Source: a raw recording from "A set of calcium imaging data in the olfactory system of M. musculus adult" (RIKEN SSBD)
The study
Two-photon GCaMP imaging in living mice, from sensory neurons to mitral/tufted cells, compares activity during nasal airflow and during odors at several dilutions.

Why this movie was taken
It is one trial of a concentration series with blank, octylamine and 'Pna' (probably phenethylamine) trials; here Pna 1:2700, read from the file label. The mouse is tracheotomized, with artificial sniffing at one cycle per 0.6 s (inferred). GCaMP3 is in olfactory bulb mitral/tufted cells, probably dendrites in glomeruli (inferred). Both panels show the same 509 x 24 µm strip, 0.66 µm per pixel. Top: gray fluorescence, fixed contrast, lightly smoothed. Bottom: dF/F against the mean of 48-53 s, 4 µm blur: black no change, red +30%, yellow +80%, white +150% or more, blue -25%, cyan -50%. 207 frames, each the mean of 3 scans, 0.106 s apart, cover 48.0-69.8 s of a 73 s recording. Odor onset, about 55 s, is estimated from sampled trials of the series, not recorded; odor end is unknown. No motion or bleaching correction; detector offset not subtracted. The recording was not chosen for its content and may be uneventful.

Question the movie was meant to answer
Does fluorescence in the strip change with this odor dilution or with the sniff cycle, and if so where, when and in which direction?

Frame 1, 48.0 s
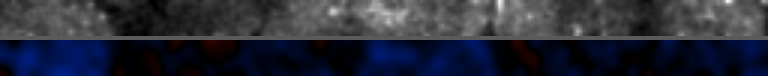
Mitral and tufted cells are the output neurons of the olfactory bulb. Each usually sends its apical dendrite into one glomerulus, where the tuft receives input from sensory neurons that express the same odorant receptor. When glutamate excites the tuft, calcium enters and GCaMP3 brightens, while periglomerular and short-axon cells provide inhibition that can lower activity. Sensory neurons can also respond to airflow itself, so artificial sniffing alone may drive a rhythm every 0.6 s. The trial asks whether dilute Pna, expected near 55 s, adds to, suppresses or reshapes that activity.

The strip crosses several brighter, finely mottled territories separated by dimmer tissue, probably dendritic tufts in neighbouring glomeruli with sparsely labelled periglomerular space between them. Before odor, calcium is not uniform: the territory at the strip's left end and another just right of its middle, roughly 75-85 µm across and so about glomerulus-sized, sit modestly below their own 48-53 s mean, while the tissue between changes little. Because these dips fill whole territories, they probably reflect tufts sharing input, perhaps caught in the trough of a sniff-driven cycle; one frame cannot separate that from slow drift or movement. The small rises in dim tissue are weak enough to be noise.

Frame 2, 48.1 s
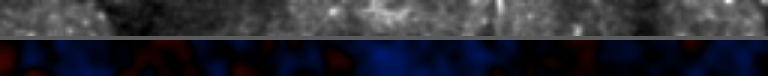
The left-end tufts move back toward their pre-odor mean within about 0.1 s: much of that territory's deficit fades, with a patch at its outer edge slightly above the mean, though its inner part stays a little low. The tufts just right of the middle remain below their mean. If the difference is real, the two presumed glomeruli are not moving in step, as expected if airflow drives their sensory inputs with different strength or timing within the sniff. It also makes a uniform brightness drift a less likely explanation for the left-end dip.

The speed suits the start of a calcium rise, since GCaMP3 can begin to brighten within about 100 ms of firing, although it decays more slowly. Still, the step is small, close to the patchy frame-to-frame noise elsewhere, and slight tissue movement could contribute. A sniff-locked rhythm would have to return about every 0.6 s, or roughly six frames. Odor is not expected yet.

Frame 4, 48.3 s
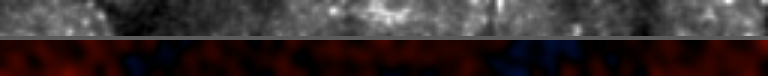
The tufts in most of the presumed glomeruli now gain a little calcium together, as expected if one sniff's airflow drives many sensory inputs at nearly the same time. The left-end tufts, already recovering, go clearly above their pre-odor mean first. The tufts just right of the middle reach their mean about 0.1 s later than that recovery began and rise slightly above it by 48.3 s, when the right-end territory follows. The earlier mismatch therefore looks more like a lag of about one frame than opposite responses, perhaps from differences in sensory drive or local inhibition.

A stretch about 55 µm wide just beyond the middle territory does not join in. It stays within about 1% of its mean, no further than its frame-to-frame noise, so its tufts are probably little driven by this airflow pulse rather than inhibited. Because it is well labelled, its steadiness also argues against uniform brightening. The rises are small, territory averages ending only 3-5% above the mean, and a sniff rhythm still needs a repeat near 0.6 s. Odor is not expected yet.

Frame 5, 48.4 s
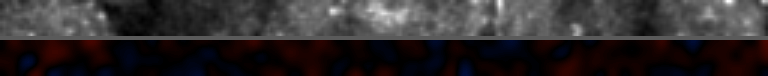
The small shared rise in the tufts is already fading. Across most of the presumed glomeruli, fluorescence returns to within about 2% of the pre-odor mean within about 0.1 s, leaving weak patches above and below it rather than whole territories moving together. The left-end tufts keep some of their gain, but unevenly. If the rise was sniff-driven, excitation is probably waning as airflow input falls, and the next trough would be due near 48.6 s.

GCaMP3 usually takes several hundred milliseconds to dim after calcium falls, but the loss here is only about 3% of total fluorescence. That needs only part of a standing calcium signal to decay, so it is compatible with the indicator's speed, although noise or slight movement in depth could add to it. The stretch just beyond the middle territory still stays near its mean. No sniff rhythm is established yet, and odor is still not expected.

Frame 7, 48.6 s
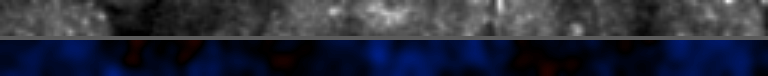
Calcium in the presumed mitral/tufted tufts falls below its pre-odor mean in several glomeruli together, about one artificial sniff after the first dip. The left-end tufts and those around and just right of the middle drop by 48.5 s. By 48.6 s the loss averages about 5-7% and fills the right-end territory more evenly. This is the trough expected near 48.6 s, so a sniff-driven rhythm gains support: excitation probably wanes between airflow pulses, perhaps helped by periglomerular inhibition. One repeat is still thin evidence.

The stretch just beyond the middle territory stays within 1% of its mean, as it did when its neighbours rose. Its tufts therefore seem weakly coupled to the airflow rather than clearly working in an opposite phase, and their steadiness argues against uniform dimming. The landmarks hold their lateral positions, so sideways movement is unlikely, though movement in depth may contribute. Odor is not expected yet.

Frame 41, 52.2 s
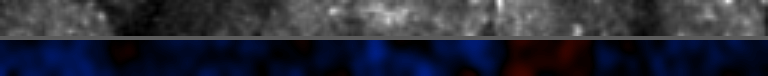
The mitral/tufted tufts keep cycling with each artificial sniff, and their resting state has not visibly changed. Six cycles after 48.6 s, the left-end, middle and right-end tufts are again below their mean, by about 4-6% on average. In the latest cycle they leave a trough at 51.6-51.7 s, the left- and right-end tufts rise by 51.8 s, the middle ones join by 51.9 s, and most fall below the mean by 52.1 s. The cycle has now returned every 0.6 s since 48 s, with swings of roughly 10-15% from trough to peak, so airflow-linked modulation is convincing. Landmarks do not shift sideways in time with it by more than a few hundredths of a micrometre, which leaves only movement in depth as a rival.

The stretch just beyond the middle territory behaves differently. It has shown almost no rhythm, about 1% or less, but in this cycle it rises to about 4% at 52.0 s and is still about 3% up now, while its neighbours fall. What little rhythm it has lags the middle tufts by a quarter to a third of a cycle, as expected if its sensory drive is weak and late; it is not a steady mirror image. This is still pre-odor baseline.

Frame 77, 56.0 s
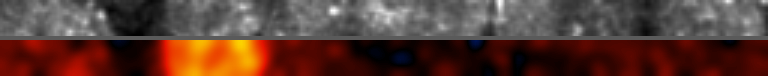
The odor has probably recruited one glomerulus. Between the left-end and middle territories, mitral/tufted tufts that sat near their mean at 52.2 s begin to brighten at 55.3 s and average about 30% up at 55.4-55.5 s, close to the estimated onset. Their calcium sags to about 22% by 55.7 s, then climbs to about 50% at 56.0 s, with the most responsive parts near 75%. This step suggests that each sniff delivers another pulse of odor-driven glutamate before GCaMP3 has decayed from the last.

The response fills a patch about 65 µm wide and stops sharply at its edges, as expected if its tufts share input from one receptor type. Landmarks stay in place, so movement cannot explain it. The centre responds less than the two flanks, perhaps because it holds fewer responsive dendrites.

The middle and right-end tufts cycle weakly through the first odor sniff, without clear lateral suppression. By the second sniff the left-end tufts reach about 14%, twice their usual pre-odor peak, so weaker excitation may be starting there too. Part of the dim tissue I called periglomerular space was evidently a quiet glomerulus.

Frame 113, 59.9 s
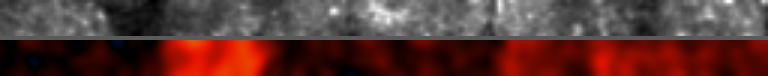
The recruited glomerulus is still being driven about 4 s after the estimated odor onset, only a little more weakly. Its tufts average 53-54% above baseline at the sniff peaks of 56.6-57.2 s and 46% at the latest peak, near 59.6 s, then ebb to 23% by 59.9-60.0 s. GCaMP3 would have faded without fresh input, so odor probably still arrives with each sniff. Sensory-neuron adaptation, presynaptic inhibition or falling odor concentration could explain the slow decline.

A weaker, broader response joined it from about 56.1 s. Tufts in a patch about 35 µm wide beside the right-end territory stay above baseline through every sniff, peaking near 26% at 57.4-58.0 s and 20-24% at 59.2-59.9 s. The right-end tufts pulse with them, reaching about 24% at 57.3 s and 16-18% in the latest sniffs. Both peak 0.1-0.2 s after the strong glomerulus, consistent with later or less sensitive sensory input.

The left-end tufts also rise, to about 18% at 56.8 s, but are back to cycling around their mean by 59.4-59.9 s. The middle tufts peak near 10-15%, slightly above their usual range. Sustained lateral suppression remains unseen.

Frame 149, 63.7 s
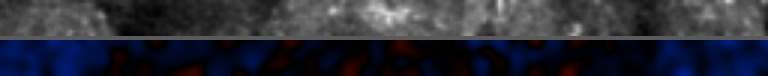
The odor-driven response has ended, and its end excites other glomeruli. The strongly recruited tufts pulse to about 44% at 60.2 and 60.8 s, give one weaker pulse of about 26% at 61.3-61.4 s, then decay with a time constant near 0.3 s to baseline by 62.1 s. The missing pulses and this smooth decay fit odor removal at about 61.2-61.3 s better than gradual adaptation.

Just then the right-end tufts and the patch beside them leap within about 0.2 s from about 10% to 44-48%, roughly twice their largest response during the odor. They pulse more weakly at 62.0-62.1 s and are back near baseline by 63.0 s. Landmarks stay in place, so this looks like an OFF response: perhaps rebound as inhibition driven by the strong glomerulus lifts, or sensory input that rises when odor leaves. OFF responses are known but rare, about 2% of responding glomerular regions in one mouse study [PMC3578271]. The middle tufts also peak a little higher than usual, at 12-13%, at 61.5, 62.1 and 62.7 s.

Sniffing continues afterwards, with troughs at 63.5-63.7 s in the end territories. The left-end tufts now stay below their mean; delayed inhibition, weaker drive or drift in depth could explain this.

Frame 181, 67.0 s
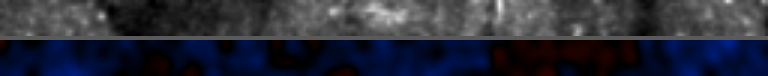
The tufts have settled back into airflow-driven cycling, with no odor response returning. The strongly recruited glomerulus stays within about 4% of its pre-odor level, averaging 2% below it, and its edge toward the middle territory is about 4% down. Its mitral/tufted cells therefore show no late rebound and no substantial suppression, which fits odor having cleared.

The left-end, middle and right-end tufts are lowest near 66.5-66.6 s and recover partly by 66.8-66.9 s, then dip again at 67.0 s. The stretch just beyond the middle territory is nearly silent, drifting from about 1% below its mean to less than 2% above it at 67.0 s. The patch beside the right-end territory still pulses, up to about 9% at 64.5 s, in step with its neighbours.

The end territories keep cycling below their pre-odor mean: left-end tufts run from about -10% to 0, averaging about -5%, and right-end tufts reach only about -2% in the latest sniff. The steadiness of the well-labelled stretch argues against uniform bleaching; reduced drive or slow drift in depth could explain the loss.

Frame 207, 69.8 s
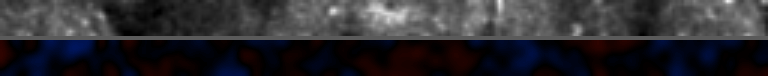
The mitral/tufted tufts end the recording still following the airflow, with no sign of the odor response returning. Left-end, middle and right-end tufts dip together at 69.5-69.6 s, reaching about 10-12% below their pre-odor mean in the end territories and 8% in the middle, and recover mostly by 69.8 s. This trough comes about five sniffs after the one at 66.5-66.6 s and fits the pre-odor spacing, so odor left no obvious lasting shift in timing. Movement in depth could still contribute to these small cycles.

The stretch just beyond the middle territory stays within about 2% of its mean throughout, so its tufts are again scarcely driven by airflow. The strongly recruited glomerulus remains near baseline, so its large change was reversible and tied to the odor period. The end territories nearly regain their mean only at this last peak. Averaged over whole sniffs they still sit about 5% low, and the middle tufts have slipped about 3% low as well. Such a slow, small decline fits gradual drift in depth or slightly weaker airflow drive better than specific odor-evoked inhibition.

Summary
Mitral/tufted cell dendrites receive glutamate from sensory neurons in glomeruli, each serving one receptor type. Before odor, the left-end, middle and right-end tufts cycled together every 0.6 s, by about 5-6% either side of their mean, probably because airflow itself drives their inputs; sniff-locked calcium is common in tufted cells elsewhere [PMC7378796]. A stretch just beyond the middle territory barely cycled.

At 55.3 s, a quiet, dim glomerulus about 65 µm wide was recruited abruptly. Its calcium pulsed with the sniffs, peaking at 50-54% above baseline (territory mean) at 56.0-57.2 s and still 44% at 60.8 s. A weaker pulse at 61.3-61.4 s was followed by decay to baseline by 62.1 s, so odor probably ended near 61.2-61.3 s. From about 56.1 s the right-end tufts and a patch beside them pulsed more weakly, to about 25%, and the left-end tufts rose briefly. At odor end, the right-end tufts and the patch gave their largest response, 44-48% at 61.4-61.5 s, fading by 63.0 s. Airflow-linked cycling continued to 69.8 s.

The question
Yes, for this trial. Fluorescence rises with the presumed odor: strongly in one glomerulus (55.3-62 s), weakly in the right-end territory and its neighbouring patch (from 56.1 s), then sharply in these last two at odor end (61.3-61.7 s). Sniff-paced change occurs throughout, both as odor pulses and as small cycles without odor. No clear odor-driven suppression was seen; the end territories later sat about 5% low, but the right-end territory falls as much in the series' blank trial.

The blank shows neither the strong response nor the burst at odor end. Pna 1:900 and 1:300 show both, with the strong response about the same size, so this movie gives no sign that 1:2700 is near threshold. Odor and sniff timing were not recorded, and movement in depth may contribute to the small cycles; lateral movement is negligible.

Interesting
1. The right-end tufts and the patch beside them respond most when odor ends. Release from inhibition driven by the strong glomerulus could cause a rebound, or their sensory input could rise as odor leaves. The event is well supported, recurring in all three Pna trials, but its cause is unknown. Vary odor duration, image the sensory axons, and block GABA receptors.

2. Odor seems to shift timing within the sniff. Before odor the strong glomerulus has a weak airflow rhythm, about 2%, in step with the left-end tufts; during odor it leads them by about 0.09 s, and leads the right-end tufts by about 0.12 s. A similar advance appears in the other two Pna trials. Confidence is moderate, because a larger, faster-rising calcium signal could peak earlier by itself. Record airflow and compare sensory axons with dendrites.

3. The strong glomerulus declines by only about a fifth over 4 s while still pulsing, then ends without rebound. Habituation after longer odor reflects reduced sensory input in other work [PMC4585128]; falling odor concentration or presynaptic inhibition are alternatives. Measuring odor concentration, imaging sensory terminals and blocking GABA-B receptors would separate them.

